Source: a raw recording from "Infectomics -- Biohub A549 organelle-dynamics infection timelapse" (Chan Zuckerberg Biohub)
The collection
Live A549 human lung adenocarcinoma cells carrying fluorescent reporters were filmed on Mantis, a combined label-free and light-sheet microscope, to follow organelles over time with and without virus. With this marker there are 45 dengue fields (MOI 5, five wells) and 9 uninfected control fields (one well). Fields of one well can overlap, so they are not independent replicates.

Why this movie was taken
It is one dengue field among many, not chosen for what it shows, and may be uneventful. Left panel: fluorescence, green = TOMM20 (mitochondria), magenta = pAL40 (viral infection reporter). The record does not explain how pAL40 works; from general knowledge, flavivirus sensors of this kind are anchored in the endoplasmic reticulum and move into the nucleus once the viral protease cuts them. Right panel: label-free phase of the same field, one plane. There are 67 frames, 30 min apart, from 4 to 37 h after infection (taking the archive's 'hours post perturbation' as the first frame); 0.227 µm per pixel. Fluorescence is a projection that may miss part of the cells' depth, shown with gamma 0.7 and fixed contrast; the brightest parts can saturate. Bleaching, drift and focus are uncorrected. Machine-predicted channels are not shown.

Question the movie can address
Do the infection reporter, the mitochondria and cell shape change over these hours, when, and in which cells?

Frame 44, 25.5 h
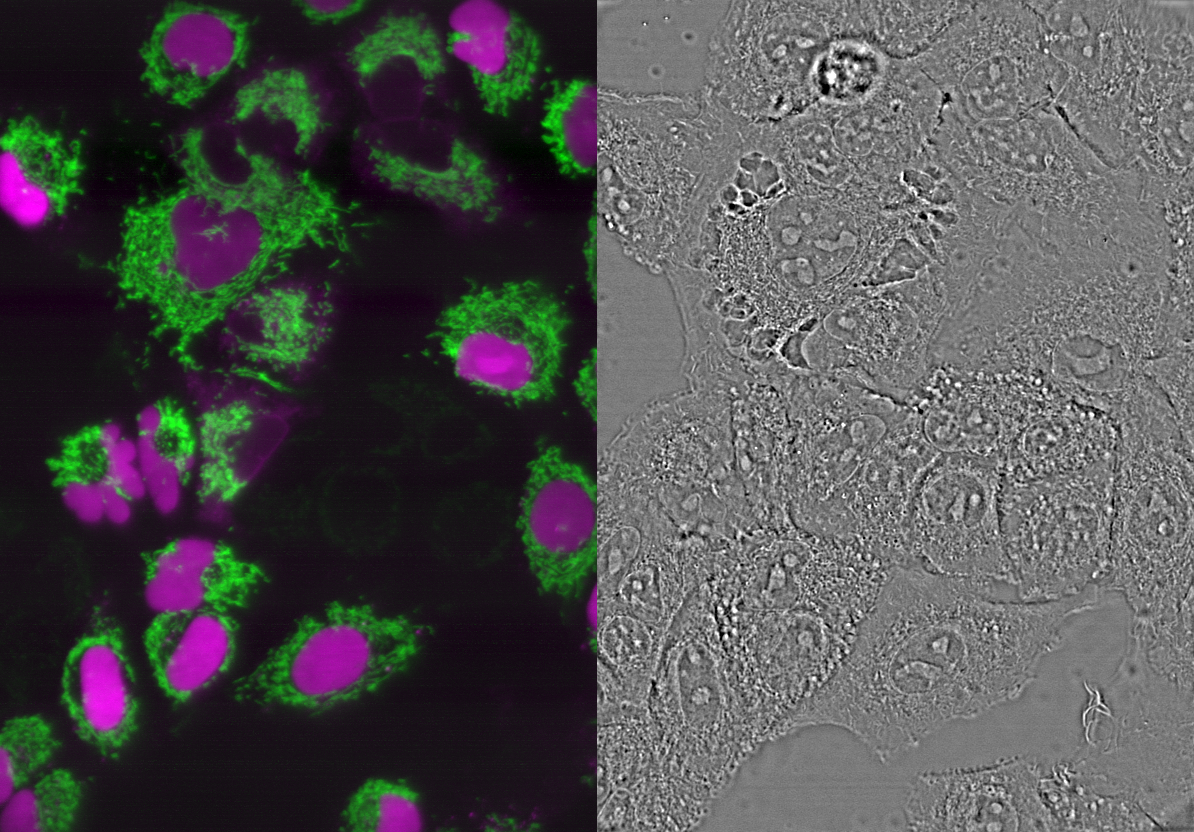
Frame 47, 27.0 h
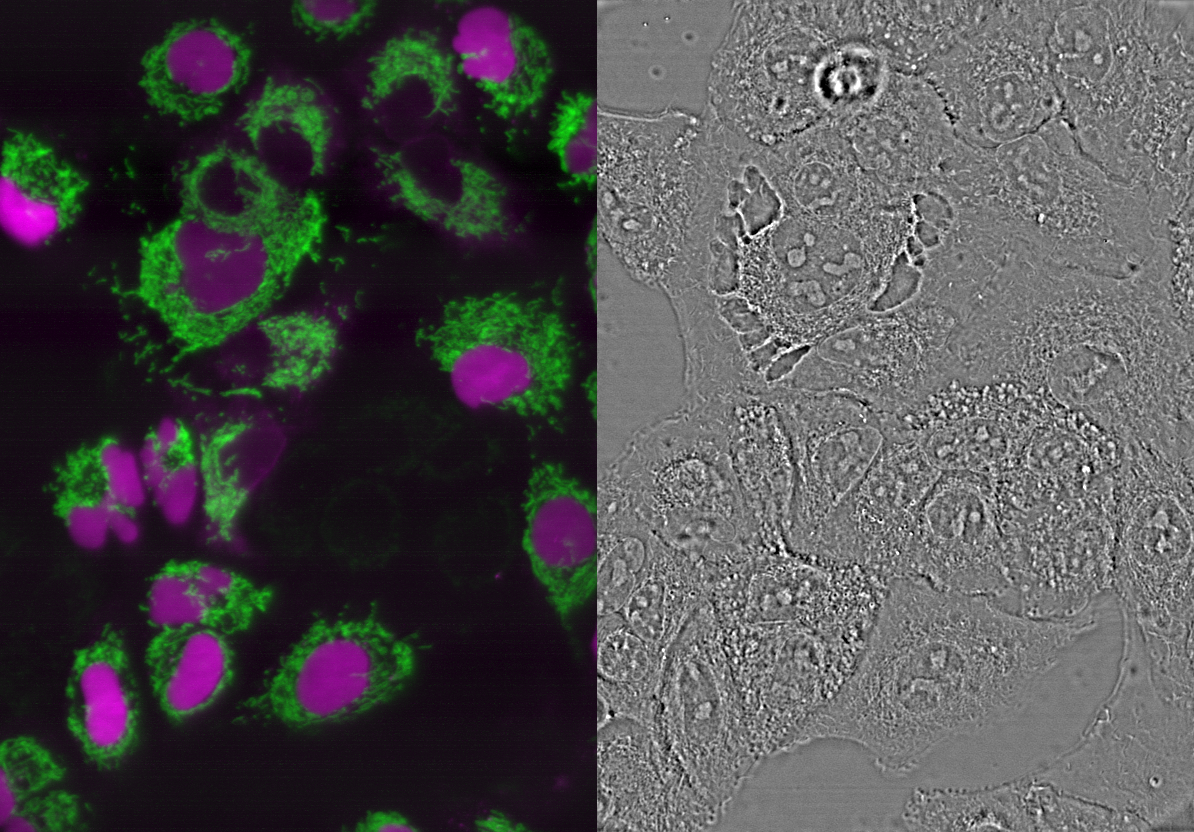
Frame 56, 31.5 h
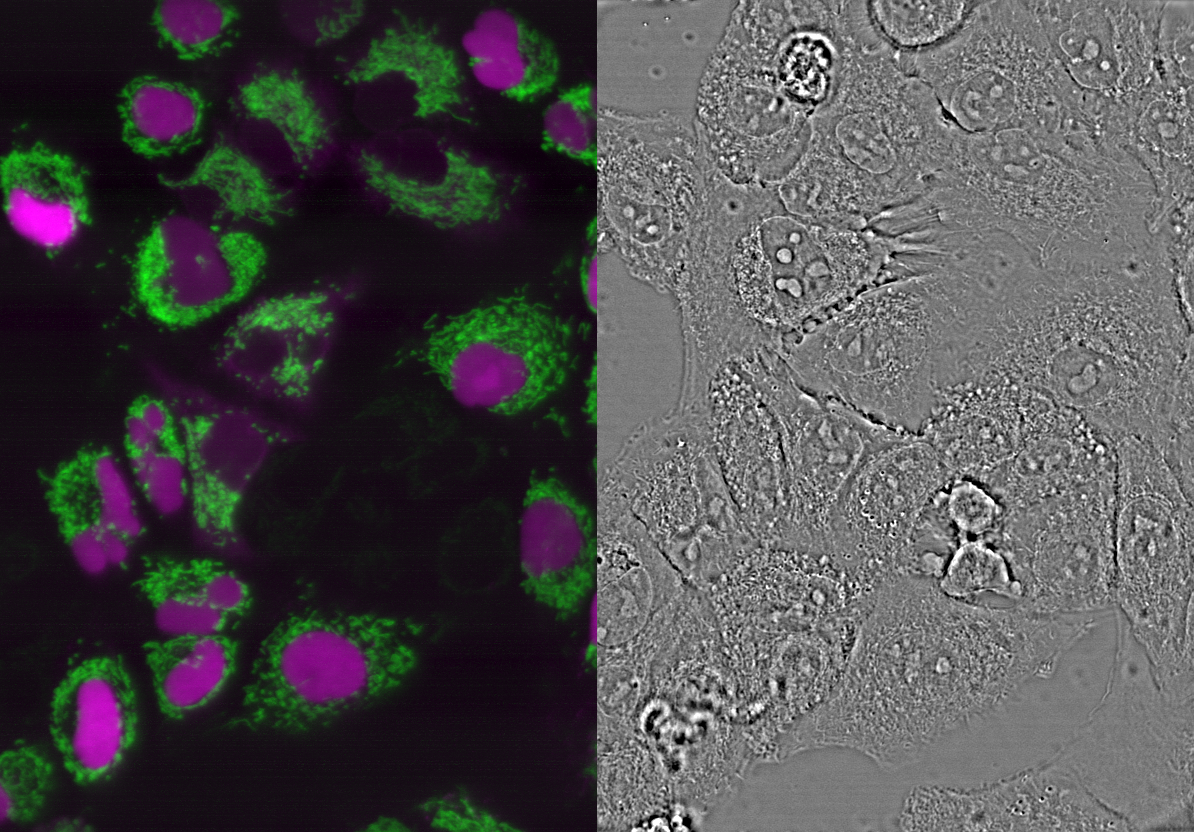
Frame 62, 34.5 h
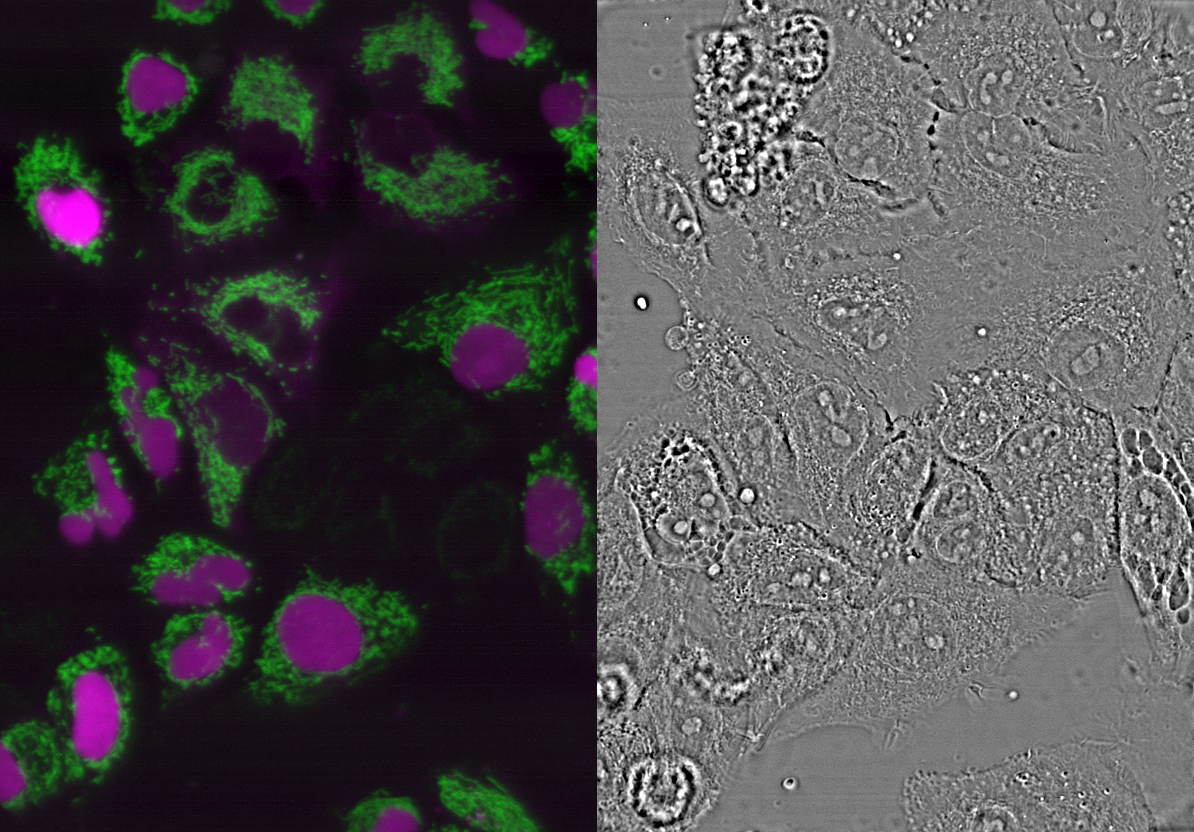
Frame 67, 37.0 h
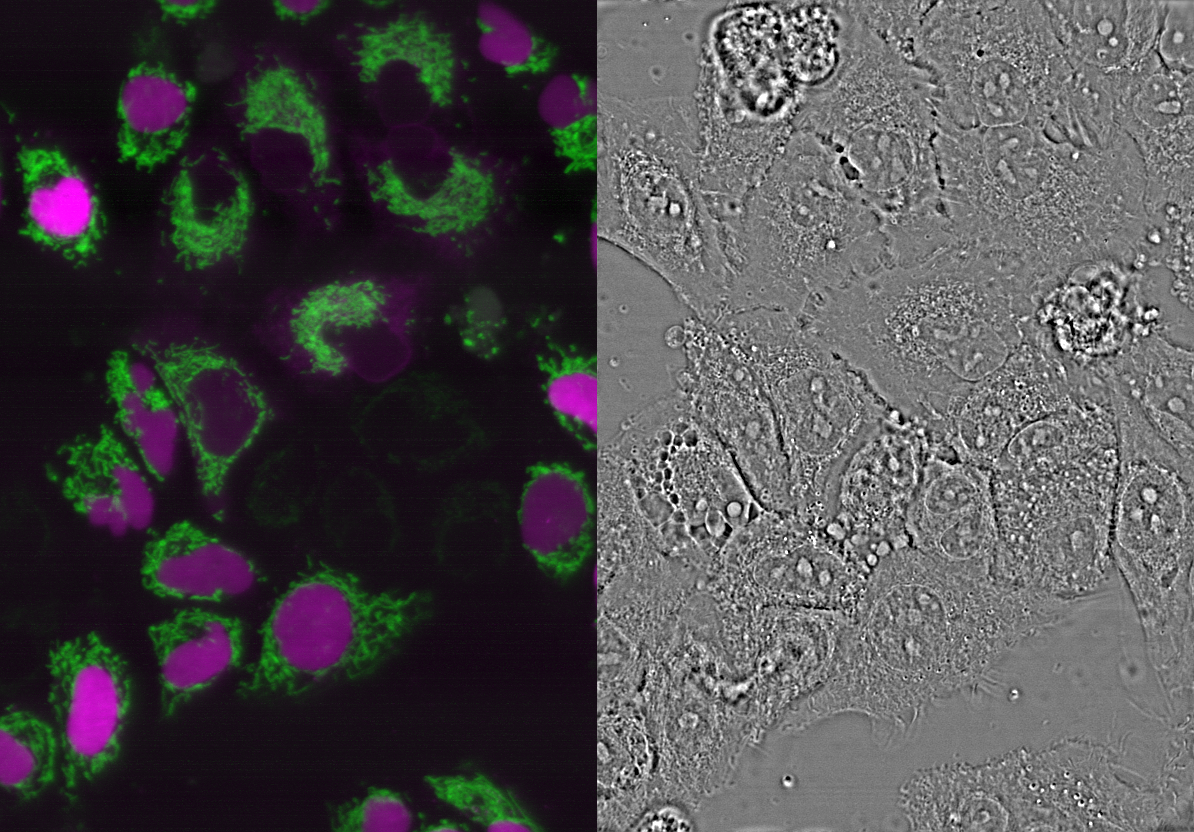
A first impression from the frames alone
A nucleus pinches off a near-separate lobe without mitosis, then the lobe rejoins. Seen: the oval nucleus becomes bilobed by 23.5 h, carries a small round body that looks almost separate at 29-31.5 h, and is one elongated notched nucleus again by 33-37 h. pAL40 stays in both parts and mitochondria occupy the cleft. Inference: this looks like reversible envelope deformation by cytoskeletal or organelle pressure rather than apoptotic fragmentation, which would not normally reverse.

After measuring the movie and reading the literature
A nucleus almost pinches in two, then recovers
In one dengue-infected lung cancer cell, without cell division, the nucleus squeezed out a round lobe that looked almost detached for a few hours and then became one nucleus again, but uninfected cells in the same experiment also have lobed nuclei, so this is probably ordinary nuclear shape-shifting.

What could not be tested comes first. No z-stack, lamina, DNA or tubulin marker is available, so neither the neck's continuity nor the force is proven. The infected-versus-control frequency test failed. One event in one cell was measured.

That event is real. The cell below the lobed sister pair has a smooth oval nucleus at 23 h (solidity 0.97). A notch forms at 23.5 h and deepens. At 29-29.5 h a round lobe of about 40 um2 sits beside a body of 100-109 um2, separate at a 40%-of-peak contour. They are joined again by 32 h, and at 37 h there is one nucleus of about 190 um2, solidity about 0.95. No division was seen at any sampled time.

The weakest point between the parts falls to 0.30 of the lobe's signal above cytoplasm at 29.5 h and returns to 1.0 by 33 h. It stays above cytoplasm, and a stretched view shows a faint bridge, but blur could supply that light. A thin neck is an inference; 'near-separate' is fair.

The stated refuter was rotation. Some measurements favour it: the lobe is only 0.47-0.74 as bright as the body at 27.5-28.5 h, the visible area drops by about a quarter at 29-29.5 h, and whole-nucleus length is missing for the deepest frames. Against it, length is 19-21 um before and 20.4-21.7 um after, with two nucleoli side by side in plane, so the dumbbell was not simply turned end-on. I read it as true reshaping with some tilt. The projection, which may miss depth, could exaggerate the apparent separation; it would not easily make the notch grow and heal over 14 h. No averaging was applied by me beyond light smoothing. Apoptosis is unlikely: the cell stays spread with tubular mitochondria.

Mitochondria lie in or over the cleft, but may only fill it.

Lobing is common. By eye, one cell in well A3 and one in B4 gain and lose lobes. Uninfected cells in 2 of 2 control fields viewed at high gain also have notched, multilobed and budded nuclei. Infection is therefore not required for lobing; whether it adds to it, and whether control lobes reverse, are untested.

No paper accompanies the record. Budding with a thin stalk (PMC3206950) and cytoskeleton-dependent lobing (PMC516025, PMC8019731) are in print, read as abstracts; the nearest paper opened, PMC9640912, concerns the reporter principle. What is left is a clear single-cell time course of a known kind.

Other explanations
1. Rotation or tilt of a permanently bilobed nucleus: about 15% as the whole explanation. For: lobe signal is 0.47-0.74 of the main body at 27.5-28.5 h; visible area drops by about a quarter; the length test has no whole-nucleus value at 27.5 and 28.5-29.5 h, when pinching is deepest. Against: tip-to-tip length where both lobes are outlined alone is 19-21 um at 23-28 h, 20.4-20.6 at 30-31 h, about 21.4-21.7 at 33.5-37 h; a dumbbell seen side-on at that full length should still show its neck, and it does not at 37 h. Both nucleoli lie side by side in plane before and after. Rotation about the long axis that hides a one-sided notch remains possible in part.
2. True separation then fusion of two nuclear bodies: about 3%. For: the 40% contour breaks in two frames. Against: neck signal stays above cytoplasm; blur and 30 min sampling prevent full exclusion.
3. Apoptotic fragmentation: under 2%. The cell stays spread with tubular mitochondria and the nucleus reunites.
4. Overlap with another cell's nucleus: under 2%. The lobe emerges continuously and lies inside the same mitochondrial outline.
5. Infection contributes (more or deeper lobing): about 15%, untested; compatible with 1 to 4's exclusion or not, so not part of the same sum. Lobed nuclei in 2 of 2 control fields show infection is not required for lobing.

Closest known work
No paper on reversible nuclear lobing was opened; the nearest ones were seen as abstracts only.
PMC3206950 (abstract): interphase nuclear budding, micronuclei tied to the nucleus by a thin chromatin stalk. Same: bud without mitosis, stalk. Differs: leads to micronuclei; here a large nucleolus-bearing lobe returns.
PMC516025 (abstract): cytoskeletal perturbation affects nuclear shape in HL-60 cells. Differs: differentiating blood cells.
PMC8019731 (abstract): microtubule dynamics needed for neutrophil nuclear hypersegmentation in H. pylori infection. Differs: bacterium, neutrophils.
PMC8534263 (abstract): lobed, indented nuclei in epithelial cells lacking ZO-2. Differs: knockdown.
PMC6627020 (abstract): nuclear deformation and recoil in confined migration. Differs: pores.
Opened: PMC9640912 (passages), the nearest opened: live dengue imaging with an ER-anchored NLS reporter released by the viral protease. Same: reporter principle, live infected cells. Differs: U2OS cells; no nuclear-shape result in passages seen.
Opened: PMC13288479 (passages): West Nile and Zika replication vesicles clustered on one side of the nucleus in A549; no lobing in passages seen. PMC8699624 (word search, no match): toroidal Zika viroplasm organised by microtubules (abstract).
Left as new: only this cell's time course.

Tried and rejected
Automatic solidity score in all six movies: rejected. Controls gave 0.97-0.99 'irregular' because segmentation picks up cytoplasmic reporter when nuclei are dark, and touching nuclei merge; neither control nor dengue values are used.
Shuffled TOMM20-only crops, infected versus control: not scored; the mitochondrial void does not reliably show known lobed nuclei.
First tracker: jumped to other nuclei and discarded.
Control reporter channel at high gain: showed nuclear outlines and lobes; qualitative only. No control cell was followed densely.

